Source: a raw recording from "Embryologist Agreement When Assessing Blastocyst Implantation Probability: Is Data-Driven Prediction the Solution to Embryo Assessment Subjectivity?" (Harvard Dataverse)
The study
The deposit holds 143 recordings, each of one human IVF embryo in a microwell. Its spreadsheets show that embryologists and a model graded the videos for implantation probability, and that three embryologists gave morphology scores. There are no treatment or control groups.

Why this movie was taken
It is one recording of the collection, not chosen for what it shows, and may be uneventful. Its grades and outcome are not given. It shows a living embryo in a time-lapse incubator (EmbryoScope-type, inferred). Grey is label-free transmitted light at a single focal plane, so out-of-focus parts may be unclear; the large ring is the well wall. No stimulus or treatment is recorded; insemination method and culture conditions are unknown. 474 frames, about 15 min apart (slightly uneven), run from 0.5 h to 118.9 h on the instrument's clock; frame 100 = 25.3 h, 200 = 50.3 h, 300 = 75.4 h, 400 = 100.4 h. Clock zero is inferred to be insemination. Pixel size is not recorded. Made from compressed video, shrunk from 500 to 360 px, corner labels blanked, one fixed contrast, no registration. Abrupt whole-field changes of position, focus or brightness are probably from the instrument or handling.

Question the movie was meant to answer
What does this embryo do over the recording, when does its appearance change, and what could an observer use to grade it?

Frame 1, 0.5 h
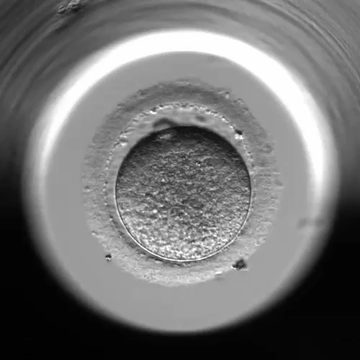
This is a human egg at the very start of development, still one large cell inside its zona pellucida, the thick glycoprotein coat that will hold the early blastomeres together. The ooplasm is evenly granular, packed with organelles and maternal RNA and protein that normally carry the embryo until its own genome takes over, mainly around the four- to eight-cell stage. The perivitelline space is wide on one side, where an out-of-focus body against the egg is probably the first polar body; a fainter smudge nearby could be a fragment of it. Granular material lines the inner zona.

No pronuclei or cleavage furrow can be seen, as expected at 0.5 h: in other human zygotes, sperm-triggered calcium oscillations drive completion of meiosis II and second polar body extrusion within hours, and pronuclei form later. Fertilisation therefore cannot yet be confirmed here. The egg is already free of cumulus cells, which suggests ICSI, though the method is not recorded. A small curved mark in the ooplasm is too indistinct to identify.

The recording asks whether this cell forms two pronuclei, cleaves on time and evenly, compacts, and builds a blastocyst with an inner cell mass and trophectoderm, the features observers grade.

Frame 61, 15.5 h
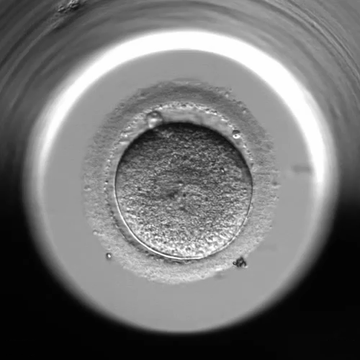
The egg completes meiosis II, very probably by extruding its second polar body. At 3.0 h a second bump rises from the cortex beside the presumed first polar body; at 3.3 h it stands out as a dome, at 3.5 to 3.8 h it is lobed and detaching, and by about 4.8 h it is a smooth, sharply outlined sphere in the perivitelline space. In this division the egg discards one set of maternal chromatids while keeping nearly all its cytoplasm. Because the body is seen growing out of the cortex while the blurred first one stays in place, drift into focus is an unlikely explanation. The timing fits activation by sperm, but parthenogenetic activation can look the same.

The ooplasm then reorganises slowly. From about 13 h its centre is less uniform, with a darker patch and small dark spots, and by 14.3 h a faint arc bounds a clearer round patch about one seventh of the egg's width. This is probably the first pronucleus forming slightly out of focus, as microtubules gather organelles around it, but a second cannot yet be counted. The curved mark seen at 0.5 h is gone by 3 h, and no cleavage has begun.

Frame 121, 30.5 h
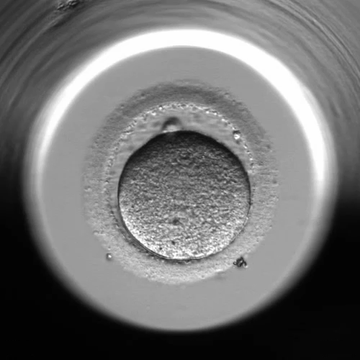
The zygote has formed two pronuclei, brought them together and dissolved their envelopes, so it is now probably in its first mitosis. Faint outlines around the centre sharpen into a nucleus with nucleolar precursor bodies by 18 to 19 h. Two overlapping outlines are visible by 21.8 h; the pair then turns until, by 28 h, two pronuclei of similar size lie side by side in contact. Together with the probable second polar body, two pronuclei make normal fertilisation much likelier than parthenogenetic activation, which after polar body extrusion usually leaves one.

Granular cytoplasm draws back from parts of the cortex around 20.5 to 25.5 h, probably as microtubules carry organelles toward the pronuclei. Both pronuclei stay clear to 30.0 h, blur together at 30.3 h and are gone at 30.5 h, while the cytoplasm becomes evenly granular to the edge. Losing both within half an hour fits CDK1-driven envelope breakdown better than drift out of focus. In embryos that made transferable blastocysts this happened at about 25 h on average, with a spread of roughly 3 h (PMC4074839), so this one is slow. The spindle is not resolved, and no furrow has formed, though the cell margin is slightly flattened beside the polar body.

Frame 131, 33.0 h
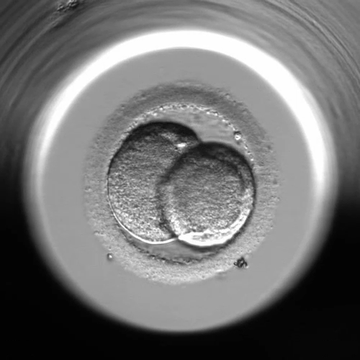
The zygote has completed its first cleavage, separating into two blastomeres in a rapid cytokinesis between 32.5 and 33.0 h. From 31.0 h a rounded zone emerges centrally, surrounded by increasingly coarse, lumpy cytoplasm by 32.3 h. This is probably the mitotic apparatus seen roughly end-on, with displaced membranes and organelles around it; a vacuole or nuclear remnant remains possible, because neither chromosomes nor spindle fibres are resolved. An actomyosin ring would then have pinched the cell, although no furrow is caught.

The daughters overlap, which suggests an oblique division axis and fits the end-on reading. The blastomere on the near side of the overlap looks somewhat smaller, but much of its sister's edge is hidden, so symmetry is uncertain. No obvious fragments were shed, and daughter nuclei are not yet visible. A bright speck in the cleft may be the displaced polar body. Other human embryos often reach two cells around 26 to 28 h, so this one remains slow, a point graders could count against it.

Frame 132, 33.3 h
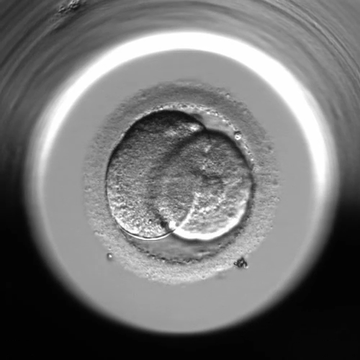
The two new blastomeres are settling after cytokinesis, probably as their mitotic cortex relaxes and they press together. Within one 15-minute step both margins shift toward the wide part of the perivitelline space and partly fill it, while the zona stays put. Their shared boundary becomes a softer band, which suggests a broader contact. Rotation of the pair or a slightly different optical section through them could contribute.

The nearer blastomere loses the distinct peripheral band seen at 33.0 h, and its cytoplasm becomes coarser and patchy. Organelles are probably redistributing as the spindle disassembles, although a curved line within its outline may be its sister's edge seen through it. If so, the cells overlap deeply, and the previous impression of unequal size remains unsettled. No daughter nucleus can be identified. The bright speck moved with the farther blastomere, so it is probably attached to or inside that cell, making a free polar body less likely. No clear fragments appear.

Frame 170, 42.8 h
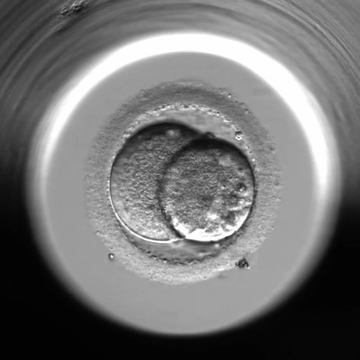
The embryo remains at two cells, with no new furrow, almost 10 h after first cleavage. In other human embryos this cycle commonly lasts about 10 to 12 h, so the pause is not yet abnormal; DNA replication is probably under way or complete, but the movie cannot show it.

Cortical activity is concentrated early. At 34.8 h the nearer blastomere has a lumpy outer margin with small blebs or fragments beside it, which are no longer distinct by 36.5 h; resorption or movement out of focus could explain this. The pair also reorients, then both cells round up and hold their positions. A small body on the nearer cell from 38 to 41.3 h could be a polar body or fragment.

Granular cytoplasm gathers centrally in the farther cell, leaving a clearer cortex, while its sister keeps a coarse outer fringe. Organelles are thus unevenly distributed, but no nuclei can be counted. The 34.8 h view supports deep overlap, and the now clearer outlines favour a smaller nearer blastomere, an asymmetry graders could mark down.

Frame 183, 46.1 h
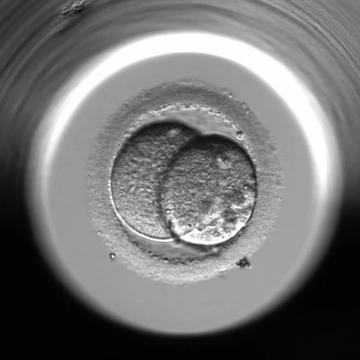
Both blastomeres are probably entering or approaching their second mitosis, though neither has a furrow at 46.1 h. The farther cell's granular cytoplasm gradually spreads into its clearer cortex, so that by 45.1 to 45.6 h it is nearly uniform. Then, between 45.6 and 46.1 h, the cytoplasm of both cells turns coarser. A similar order, even granularity and then coarsening, preceded first cleavage, which favours cell-cycle-driven release and reorganisation of organelles over random drift, but no nuclei or spindles are visible to confirm it.

The nearer blastomere changes shape in that last step, lengthening by about 5% and covering the small dark projection in the cleft. Cortical tension before division, or a slight roll of the pair, could do this. It remains the smaller cell: treating both as spheroids, and allowing for its sister's hidden edge, it holds only about 40% of their combined volume, so the first cleavage was unequal. It keeps its coarse outer fringe, and a clear patch appears beneath another part of its cortex from 45.1 h. At about 13 h, this two-cell stage is now slightly long.

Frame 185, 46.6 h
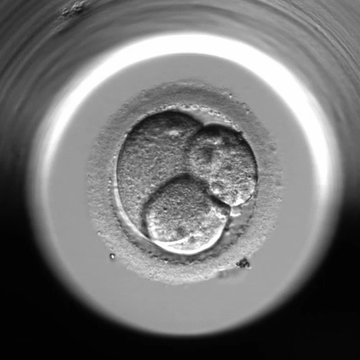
The embryo has reached three cells: the nearer blastomere completed a rapid second-round cleavage between 46.1 and 46.3 h, while its farther sister remains undivided. Its actomyosin ring probably closed within that step, as two daughters of broadly similar size appear with irregular membrane folds or small blebs in the cleft between them. By 46.6 h the daughters press together and most folds have gone, suggesting cortical relaxation and growing adhesion. The clearer, coarse cortical zone passes mainly to one daughter; the other becomes patchy, with a dark area that cannot be called a nucleus.

The farther cell lengthens against the zona and its cytoplasm turns finer. It may be in mitosis, or simply being deformed by its dividing neighbours. This division supports the earlier reading of coarsening as mitotic preparation, at least in the nearer cell.

Three cells commonly appear around 36 to 40 h in other embryos, so this one is late. The roughly 13 h two-cell stage argues against abnormally direct cleavage; the farther cell's delay will measure synchrony.

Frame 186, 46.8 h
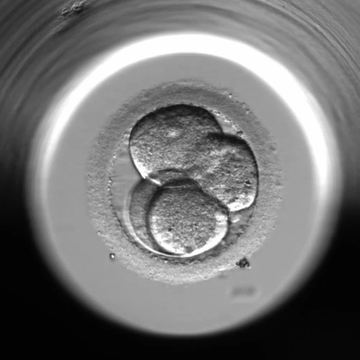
The embryo has probably reached four cells: the farther blastomere divides between 46.6 and 46.8 h, about half an hour after its sister. Its single smooth margin is replaced by two rounded ones meeting at a deep notch, and perivitelline space opens where the undivided cell had pressed against the zona. One daughter lies partly hidden beneath a daughter of the nearer cell, and their curved outlines cross. Closure of the furrow there, and the relative sizes of the new pair, therefore remain uncertain. This division supports mitosis as at least part of the reason for the earlier lengthening and finer cytoplasm.

Meanwhile, one older daughter rounds up and its clear cortical crescent gives way to even granularity, probably through organelle redistribution. Its sister flattens and loses the dark patch, which weakens any nuclear reading.

The overlap suggests a roughly tetrahedral packing, usually favourable for contacts. Other embryos often reach four cells around 37 to 42 h, so this one is late but well synchronised, with no obvious new fragmentation.

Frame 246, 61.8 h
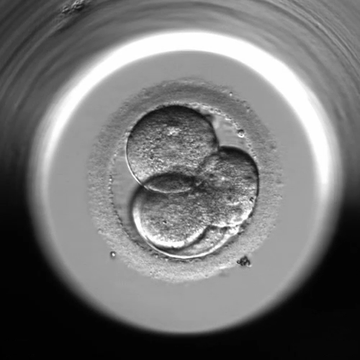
The embryo stays at four cells for the whole 15 h, so its third cleavage cycle is on the long side. None of the visible cells divides, although the deepest one is too hidden to rule out. In embryos that made good blastocysts the wait from four to five cells averaged 12 h with a spread of nearly 6 h (PMC4074839), so the pause alone is within range; it is the lateness carried over from earlier stages that sets this embryo back, since five or more cells are usual by now. Transcription from the embryonic genome normally rises around this stage; slow replication, a checkpoint or weak activation could each delay division, and the movie cannot separate them.

The cells shift early and then settle. Between 46.8 and about 54 h, the blastomere overlying the deepest cell slides across it, exposing the deep cell's opposite side, while the other two round up. This relative movement strengthens the four-cell reading. The upper blastomere, from the larger two-cell sister, is visibly bigger than the two from the smaller one. From 56.8 h positions hold nearly steady, with rounded outlines and clear notches, so there is no compaction. A few small bodies in the clefts could be fragments or polar bodies, but fragmentation remains low. Graders would probably weigh the delay and uneven cells against this clean appearance.

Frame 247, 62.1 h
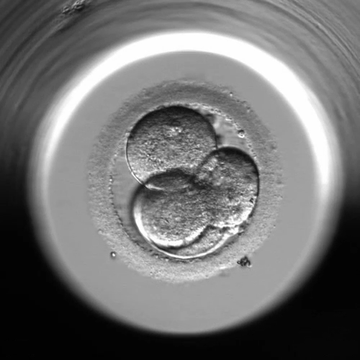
The embryo remains at four cells, but the blastomeres begin to move at their shared centre after hours of near-stillness, possibly as one or more approaches mitosis. The cell overlying the deepest one extends slightly farther across its upper neighbour. The smooth, lens-shaped overlap between them becomes ragged along its leading edge, and the neighbour's margin seen through it partly fades. The third visible cell now shows a clearer rounded border against these two, with a darker junction between them.

Cortical tension rising before division could reshape these contacts, as could a small roll of the overlying cell. The outer margins and zona hold their places, so a shift of the whole embryo is unlikely. Granularity is slightly patchier in places, a weaker cue than the coarsening before earlier cleavages. No furrow or new cell is visible, and the roughening is too local to call compaction.

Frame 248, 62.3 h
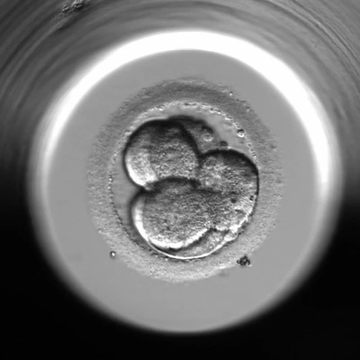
The embryo has probably reached five cells: the upper blastomere divides between 62.1 and 62.3 h, ending a four-cell stage of about 15.5 h. Its single large outline becomes a smaller, sharp daughter and a blurred one behind it. The deepest cell still shows at the opposite side, so the blurred outline is unlikely to be that cell rolling into view. The sharp daughter is about four-fifths as wide as its mother, as expected for half the volume. A faint line through it may be its sister's edge, suggesting a fairly even split along an oblique axis.

The earlier movement at the shared centre now looks like this cell preparing for mitosis. Its rounding daughters pull away from the overlying cell, and the lens-shaped overlap disappears. A small round body beside the blurred daughter could be a bleb, fragment or polar body. The other three cells show no furrow. Five cells often appear around 48 to 54 h elsewhere, so development remains slow, but it has not arrested.

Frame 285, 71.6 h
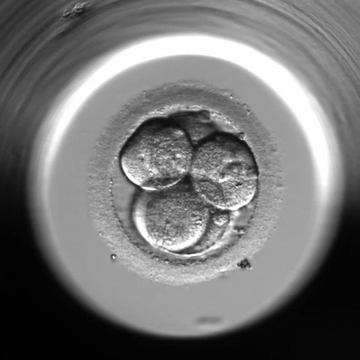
The embryo probably stays at five cells for these 9 h, with its blastomeres relaxing and re-packing rather than dividing. The lens-shaped overlap lost at division is back by 63.8 h and persists, which supports transient mitotic rounding: the sharp new daughter softens and spreads over its neighbour again. Its blurred sister flattens into a wedge against the zona.

The third visible cell slowly draws into a rounder, sharper outline, most clearly from 67.1 h. By 71.6 h it contains a curved dark feature, which could be a membrane fold, an underlying cell's edge or reorganised cytoplasm. Rising cortical tension before mitosis is possible, but there is no furrow. A small round body in the cleft below it may be a fragment.

The three undivided blastomeres are now about 25 h past their last division, far beyond a usual cycle, so checkpoint delay or arrest is becoming plausible, although a hidden division cannot be excluded. Other embryos often have about eight cells by now, and graders would probably penalise this low, asynchronous count.

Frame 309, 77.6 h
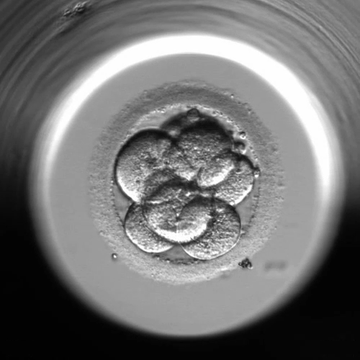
The embryo has resumed cleavage and reaches at least seven cells, perhaps eight, so the lagging blastomeres were delayed rather than permanently arrested. In one step between 73.3 and 73.6 h, the large overlying blastomere gives way to a smaller rounded cell, about four-fifths as wide, beside another outline, as an even division would produce. Rapid shape changes with ragged membrane folds follow at 73.8 to 74.1 h, and by 74.6 h three overlapping outlines occupy the space formerly shared by that cell and the deepest one. By 76.6 h a notch splits the central outline in two, so the deepest cell has probably divided as well, although re-packing hides when.

The third visible cell follows between 77.3 and 77.6 h, splitting into two overlapping daughters. Its earlier streaks and dark spots could have been cortical folds or small bodies on its surface; small bodies remain beside it and may be fragments. These cycles lasted roughly 27 to 31 h, consistent with slow replication, checkpoint delay or late genome activation. Adjacent boundaries had softened by 74.6 to 76.6 h, suggesting stronger contact, but the cells are still distinct, without compaction. Graders would weigh renewed division against persistent lateness and asynchrony.

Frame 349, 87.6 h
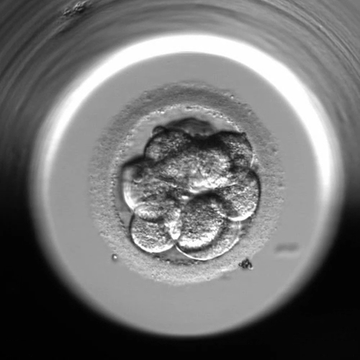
The embryo spends most of this interval re-packing, then divides again: both upper parts of the mass cleave in quick succession from about 86.9 h. Until 86.6 h the two large upper blastomeres keep their broad rounded outlines, while the overlap among the lower cells slowly shrinks and separate borders emerge, probably as contacts and tension readjust after the earlier cleavages. At 86.9 h a new rounded cell pushes out beside the more central one, and by 87.6 h several smaller outlines occupy the upper cells' place and perivitelline space opens beside them. Rolling contributes, but cannot easily explain the loss of both large outlines.

The count is probably nine or more, though deep overlap prevents an exact one. The larger upper cell can be followed back to the sharp daughter born at 62.3 h, so its cycle lasted about 25 h. Its neighbour is more likely a daughter of the 77.6 h division; if it was the one that split, rather than the blurred cell behind it, it needed only about 9 h, and the cells' cycles remain widely unequal.

Central boundaries are now less distinct, which could mean growing E-cadherin adhesion or simply stacked cells. The scalloped outer margin argues against compaction. Many embryos are compacting or morulae by now, so graders would still see delay, but continued division.

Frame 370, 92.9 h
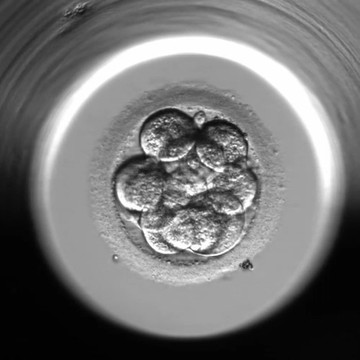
The embryo has reopened into distinct rounded blastomeres, and one of the lower cells probably divides between 92.1 and 92.9 h. By 88.6 h the crowded upper cells have separated into a ring of sharp outlines around a smoother central region, probably as newly divided cells settle into looser packing. This weakens E-cadherin adhesion as the reason for the blurred boundaries at 87.6 h; stacking fits better. The central region is more likely a gap or a deeper cell seen through it than a blastocoel, since no sealed outer epithelium has formed.

The arrangement then holds until 92.1 h. In the last step the large lower cell's broad rounded border is replaced by smaller overlapping outlines, and granular cytoplasm fills much of the centre. Division explains this best, though cells rolling inward could contribute. The small round body now clear between the two upper cells is probably a fragment or polar body that emerged from the cleft. Ten or more cells are likely, but continued rounding and deep notches near 93 h mean compaction is late, a point graders would weigh heavily.

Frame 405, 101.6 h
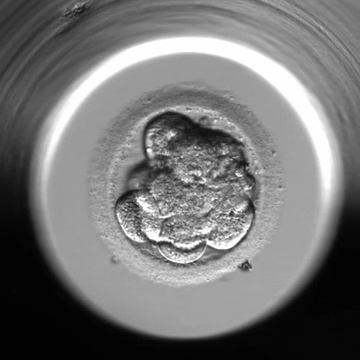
The embryo keeps dividing, then begins to compact, though only partly and late. Until about 95.9 h its rounded blastomeres mostly hold their places. At 96.1 h the lower cells abruptly change: a smaller rounded cell separates from its neighbour, space opens between them, and by 97.4 h several lobes replace the earlier outlines, so a division there is probable. The large lower cell on the other side stays whole to 98.9 h and is replaced at 99.1 h by smaller rounded cells. Rolling still makes lineage and exact count uncertain.

Granular cells move across the centre from 98.1 h, and by 101.6 h many internal borders have faded and the notch between the two upper cells has become a gentler slope. That progressive smoothing favours E-cadherin adhesion and cortical actomyosin flattening the cells together; the blurring at 87.6 h lacked it. Stacking still contributes, so the next hours must show that it lasts.

Several cells still bulge outside the mass. One at a flank becomes smooth and translucent from about 98 h, perhaps a swollen or organelle-poor cell or one partly out of focus, and some may be excluded. The filled centre further weakens any blastocoel reading of the earlier gap. Compaction began at about 79 to 88 h on average elsewhere, later when partial (PMC9883889), so graders would note both the delay and its incompleteness.

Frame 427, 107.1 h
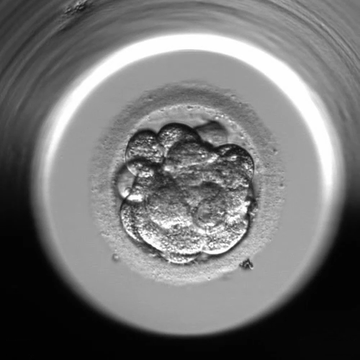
The embryo is compacting regionally: the lower cells knit together while the upper ones stay rounded and keep dividing. Between 101.6 and 104.4 h the bulging lower cells draw into a broad mass with a smoother outer margin and fading internal borders, and this persists through 106.1 h. That persistence strengthens the case for adhesion and cortical flattening. The upper notch re-deepens from 103.4 h, however, so its smoothing at 101.6 h was not lasting compaction.

The large upper cell probably divides between 104.4 and 105.4 h, replaced by a sharp round daughter and a blurred neighbour. By 107.1 h several rounded cells line this side, through further division, rolling or both. Small bodies seen at 105.4 h may be blebs or fragments.

At 107.1 h a rounded outline appears within the lower mass, perhaps a cell, vacuole or early fluid pocket; no blastocoel is established. A translucent body bulges at one flank, possibly a swollen or excluded cell. Graders would probably note late, partial compaction with excluded cells, when many embryos are already cavitating.

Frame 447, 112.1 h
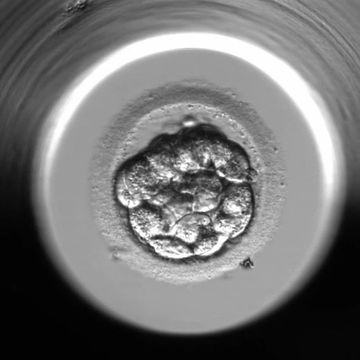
The embryo extends compaction to its upper cells, then probably begins to cavitate. From 107.9 to 109.6 h internal borders blur across most of the mass. The rounded upper cells draw in, and by 111.4 h their deep notches have become a shallowly scalloped margin, so most were late to join rather than excluded, as I had suggested. E-cadherin adhesion and actomyosin tension probably drive this.

From 110.4 h thin curved boundaries appear inside. By 111.4 to 112.1 h granular cells surround a smoother, clearer centre crossed by fine membranes. In other embryos, an outer epithelium sealed by tight junctions pumps sodium inward and water follows, first forming small pockets. Renewed cell rounding with gaps, or vacuoles, could look similar, and neither expansion nor a distinct inner cell mass is visible yet.

The rounded outline of 107.1 h is gone by 107.9 h, weakening its reading as an early fluid pocket. A small body remains excluded at one flank. Graders would probably credit this progress, though it is late.

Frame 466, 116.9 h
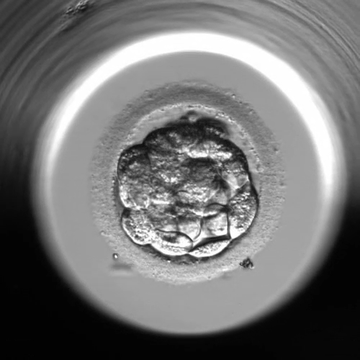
The embryo fills with fluid-like pockets, loses them in one abrupt collapse, and starts to refill. From 112.9 to 114.4 h the clear spaces widen and move outward, so that angular compartments crossed by thin, straight membranes lie beneath the lower outer cells and along one flank, around a granular central mass. Outer cells form flattened caps over them, as expected if an ion-pumping, partly sealed layer is collecting water beneath cells that stay joined at their edges.

Between 114.4 and 114.6 h the compartments vanish together, the flank above them draws inward by several per cent of the embryo's width, and granular cells close up. The zona stays equally sharp and in place, so a focus shift is unlikely. Fluid probably escaped through a junction that opened. In other human embryos such collapse is common during expansion, usually followed by re-expansion, with its mechanism unsettled and lower euploidy and ongoing pregnancy rates on average (PMC10546075); those studies concern larger cavities than this.

Pockets return beneath the lower cells by 115.1 to 115.4 h and are wide, angular and membrane-bounded again by 116.9 h. That speed fits refilling better than spherical vacuoles. The embryo barely enlarges, the zona stays thick and notches persist, so sealing is incomplete. Blurred bodies outside the upper mass may be excluded cells or fragments. Graders would probably call this at most an early blastocyst, with no distinct inner cell mass.

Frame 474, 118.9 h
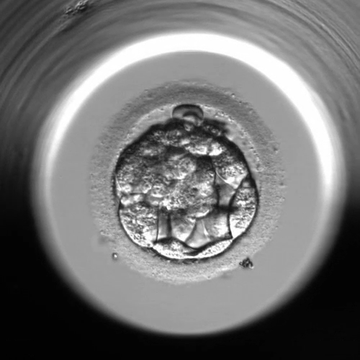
The embryo is now most probably cavitating. Unlike the pockets lost at 114.6 h, the re-formed clear compartments last through this interval and spread. From 117.6 h they extend along the lower cells, and by 118.4 to 118.9 h up one flank, separating flattened outer cells from a granular central mass. Thin, straight bridges still cross them, probably cell contacts or processes stretched as ion-driven fluid collects. Losing and refilling the same spaces weakens the alternative of organelle-poor cytoplasm.

The outer notches become shallower and the margin rounder, consistent with an epithelium sealing under tension. The flank that had drawn in is back at its pre-collapse position, yet the embryo barely enlarges beyond it and the zona stays thick, so pressure is probably low. The central mass may include future inner cell mass, but fate cannot be read here.

A small body outside the upper cells abruptly doubles in width into a translucent dome between 118.6 and 118.9 h, perhaps a swelling bleb or a lysing excluded cell. Graders would probably see an early, unexpanded blastocyst: late, asynchronous, but still progressing at the recording's end.

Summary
A human zygote divides its stored cytoplasm into smaller cells inside the zona, then those cells adhere, seal and pump fluid to form a blastocyst. This one extruded a probable second polar body from 3.0 h, free by 4.8 h. It showed two pronuclei by about 22 h and lost them at 30.3 to 30.5 h. It cleaved unequally to two cells between 32.8 and 33.0 h, to three at 46.1 to 46.3 h and probably four by 46.8 h. One blastomere divided at about 62.3 h, but the others waited until 73.3 to 77.6 h, giving at least seven cells. Further divisions made ten or more likely by 92.9 h, when the cells were still rounded. Compaction, probably driven by E-cadherin and actomyosin, began partially near 101.6 h and reached most cells by 111.4 h. Clear pockets, most probably fluid beneath a sealing outer layer, spread from about 110.4 to 114.4 h, collapsed within one 15-minute step, re-formed from about 115.4 h and spread again by 118.9 h. The embryo barely expanded.

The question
The movie answers partly. The embryo develops from one cell to a probable early, unexpanded blastocyst. Its appearance changes at pronuclear loss (30.3 to 30.5 h), cleavage (33.0, 46.3 to 46.8, 62.3 and 73.3 to 77.6 h, then at 86.9 to 87.9 and, less certainly traced, 92 to 105 h), compaction (101.6 to 111.4 h), probable cavitation (from 110.4 h), collapse (114.6 h) and refilling (115.4 to 118.9 h). An observer could credit two pronuclei, low early fragmentation and continued progress, and mark down slow timing, unequal first blastomeres, the asynchronous third cycle, late compaction, excluded material and collapse. The frames at 42.8, 62.1 and 92.9 h show the delay; 118.9 h shows the endpoint. Exact late counts, inner cell mass and trophectoderm quality remain unclear. Grades and implantation outcome are not given, so implantation potential cannot be judged.

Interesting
1. Four blastomeres born within about half an hour had very different third cycles: about 15.5 h for one, which is within the usual spread, and probably 27 to 31 h for the others, including that cell's own sister. Unequal replication stress, chromosome errors or genome activation could explain this. I am fairly confident of the asynchrony, not its cause. Multi-plane lineage tracking with single-cell genome and RNA sequencing could test it.

2. The first cleavage gave the nearer blastomere only about 40% of the volume, and it kept a coarse, clear cortical zone (42.8 h), which passed mainly to one daughter at 46.3 h. Organelles or lipid may have been partitioned unequally, perhaps affecting later cycles. Confidence is moderate for the pattern, low for consequences. Mitochondrial and lipid imaging with lineage tracing could test it.

3. The clear pockets collapsed between 114.4 and 114.6 h and refilled within about an hour, and thin, straight bridges cross them at 118.9 h. Leaky junctions could explain the loss, and bridges may be stretched contacts between outer and inner cells or membranes between separate pockets. The collapse and bridges are clear, their causes uncertain. Three-dimensional actin, E-cadherin and tight-junction imaging with a fluid tracer, in donated research embryos, could distinguish these.

